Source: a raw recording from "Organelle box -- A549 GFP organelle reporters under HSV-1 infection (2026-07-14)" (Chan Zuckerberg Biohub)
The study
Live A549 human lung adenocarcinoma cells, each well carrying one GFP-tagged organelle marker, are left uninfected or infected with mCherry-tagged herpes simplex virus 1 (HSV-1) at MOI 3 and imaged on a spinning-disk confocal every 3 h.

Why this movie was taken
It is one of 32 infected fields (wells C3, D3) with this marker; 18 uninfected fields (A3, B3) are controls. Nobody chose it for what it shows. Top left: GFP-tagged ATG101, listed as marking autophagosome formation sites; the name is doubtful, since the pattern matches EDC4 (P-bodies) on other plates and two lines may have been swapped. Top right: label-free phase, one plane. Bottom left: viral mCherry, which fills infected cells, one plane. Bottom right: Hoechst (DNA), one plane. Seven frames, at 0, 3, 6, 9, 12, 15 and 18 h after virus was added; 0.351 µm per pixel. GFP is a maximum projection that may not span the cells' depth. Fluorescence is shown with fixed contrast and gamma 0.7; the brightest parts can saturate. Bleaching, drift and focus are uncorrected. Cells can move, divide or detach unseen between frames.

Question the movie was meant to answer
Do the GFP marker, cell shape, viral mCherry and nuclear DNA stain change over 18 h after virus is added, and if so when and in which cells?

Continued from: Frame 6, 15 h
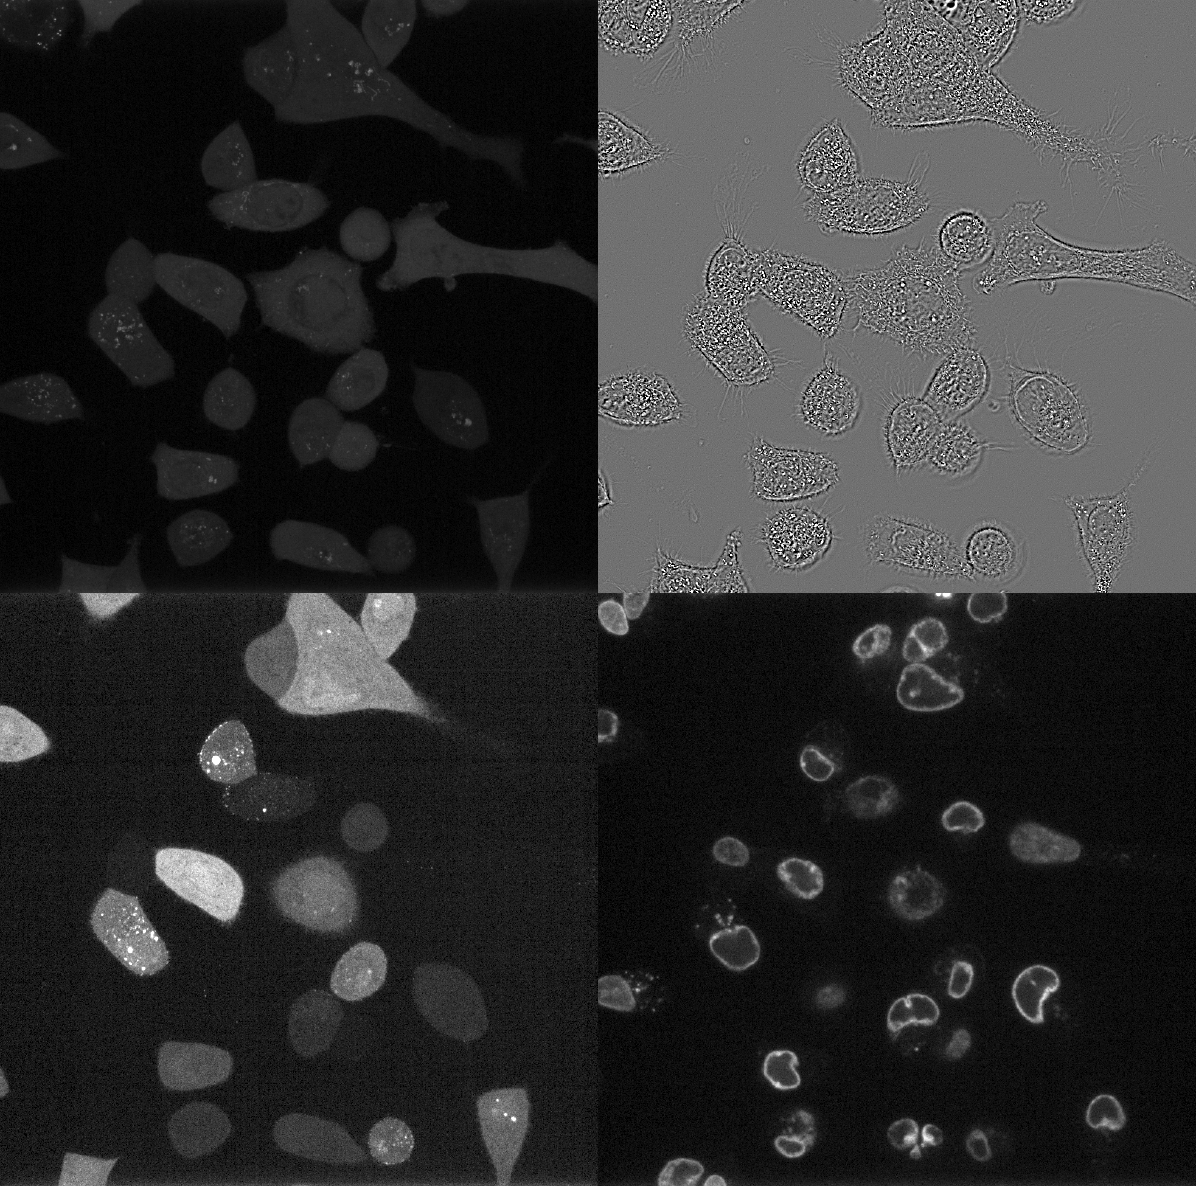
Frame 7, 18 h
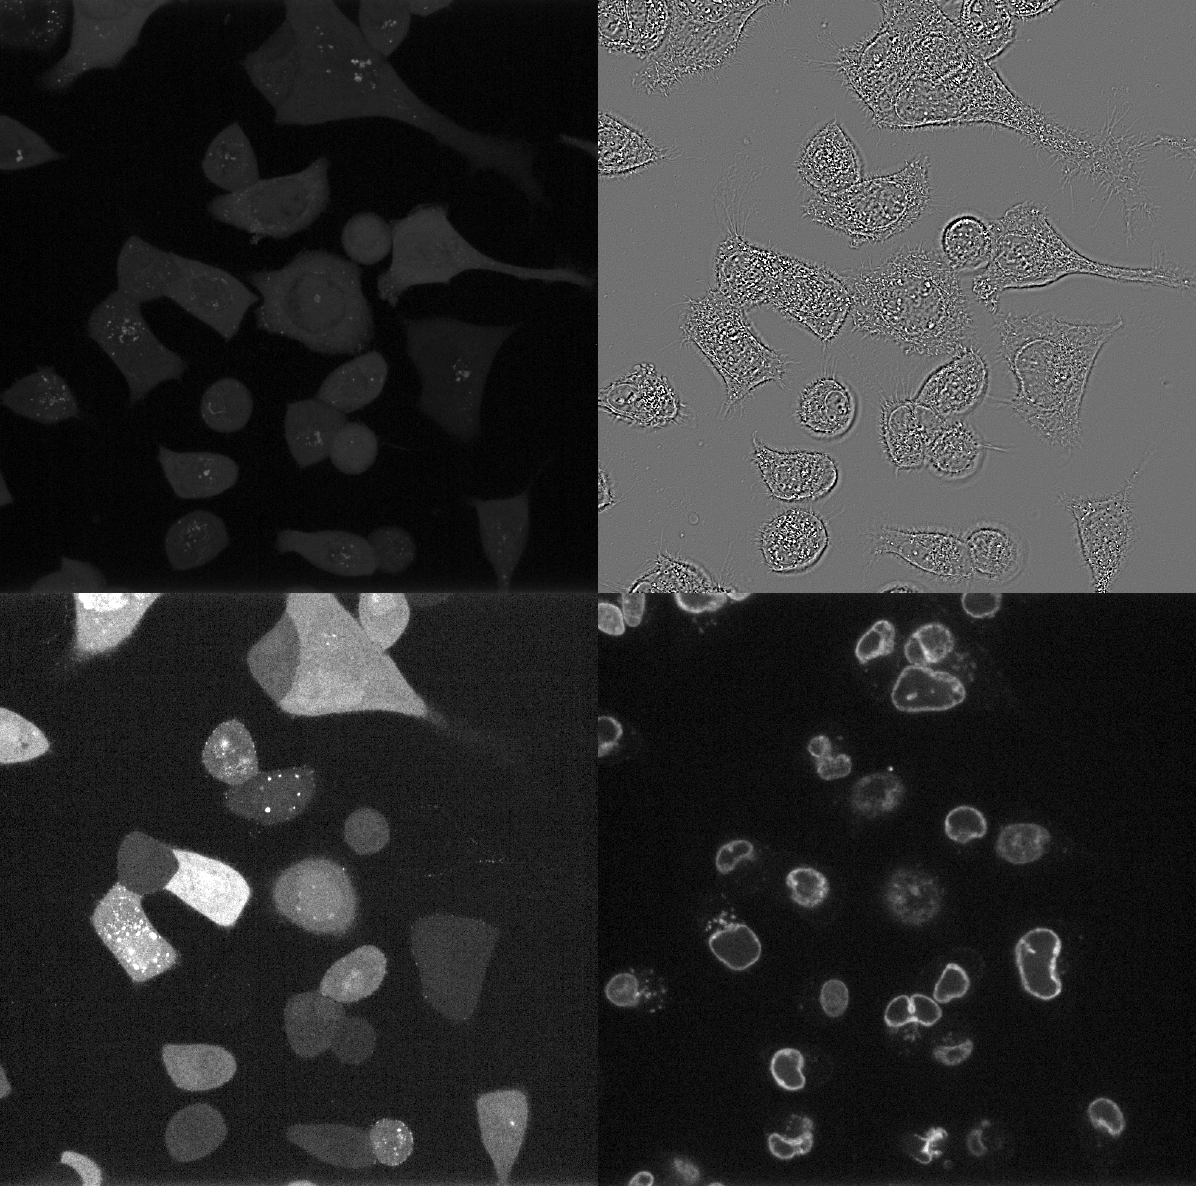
HSV-1 infection is still advancing unevenly, and the right-edge cell that had seemed spared is now changing. It has pulled in its broad extension to a thin tail, and its smooth, elongated nucleus is rounder, notched and patchier, with the beginnings of a rim. It still lacks mCherry, so this resembles the early retraction of other cells and is probably a late infection, perhaps by progeny virus.

mCherry has risen in the dim cell of the left trio and in the lower-right cell of the central cluster, which was barely positive at 15 h. Sharp steps between touching cells again argue against fusion there. The contracted right-hand cell has spread again despite its large hollow nucleus, so retraction is reversible.

Nuclei are deforming further: the upper spotted cell's ring has become lobed, and the lower cell's lobes have crumpled into bright strands while its mCherry stays flat, making nuclear collapse more likely there. GFP puncta have gathered into a tight cluster in one cell of the central group and remain clustered in the right-hand cell, while its lower-right neighbour in that group keeps only about one bright punctum. Both cluster cells are mCherry-positive, so puncta number still does not track the reporter simply.

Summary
HSV-1 takes over A549 cells by delivering its genome to the nucleus, expressing viral genes and building replication compartments, known to displace host chromatin (PMC6832731). At 0 h, cells were mostly spread and mCherry-negative, with textured nuclei and variable GFP puncta. By 3 h several cells had retracted, including some that became the first mCherry-positive cells at 6 h. At 9 h chromatin formed rims around dark interiors in several positive cells and in one cell with mCherry barely above background. From 12 to 18 h, mCherry appeared in most of the field at very different levels, and more nuclei hollowed, rounded or became lobed, probably as compartments expanded. Infected cells still moved, and some spread again; sharp mCherry steps argued against fusion at several contacts, though part of the broad upper body remains ambiguous. At 18 h the right-edge cell began changing without mCherry, while a few others remained negative. Infection was therefore unsynchronised, with adhesion, reporter expression and chromatin changing on separate schedules; reporter onset is known to vary by more than 3 h between cells even at MOI 5 (PMC5671993).

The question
Largely yes, except for GFP. Cell shape changes from 3 h in many cells, usually before mCherry: cells covered about half of the field at 0 h and under a third by 9 h, whereas in two uninfected fields they spread further throughout, so handling alone is an unlikely cause. mCherry clearly appears in four cells at 6 h, in about seven more at 9 h and in most by 15–18 h; uninfected fields stay at background. Chromatin rims are clear from 9 h, mainly in positive cells, and widespread by 15 h, without a matching change in those uninfected fields, although rounding and focus affect single-plane images. The GFP answer is weak: the early loss of puncta occurs at least as strongly without infection, so it is not evidence of viral mRNA decay. Later, puncta persist in positive cells and in several gather into larger clusters and short strings, also seen in another infected field, but their number does not track mCherry. Projection depth and doubtful marker identity limit interpretation.

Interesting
1. Retraction is reversible. The right-hand cell contracted by 9 h, then spread by 18 h with a large hollow nucleus. This could mean early adhesion loss is separate from later cytopathic effect; the respreading is clear, its cause uncertain. Image every 10 minutes with actin and paxillin reporters, comparing mock and UV-inactivated virus.

2. Nuclear remodelling and mCherry level are uncoupled. That same cell was hollow with barely detectable mCherry at 9 h and stayed dim at 18 h, while the brightest cell, left of centre, kept a patchier nucleus. Reporter output may depend on incoming genome number or promoter timing. Moderately sure; test by staining ICP8 and viral DNA in cells tracked live.

3. mCherry forms bright spots in some infected cells but not their neighbours, from 9 h. Many lie over hollow nuclei, which favours viral assemblies or aggregates over lysosomes for those; others lie at the cell edge. From 12 h they overlap GFP puncta no more than chance, so they are probably not the same structures. Their presence is clear, their identity unknown. Test with ICP8, capsid and LAMP1 staining at high resolution.

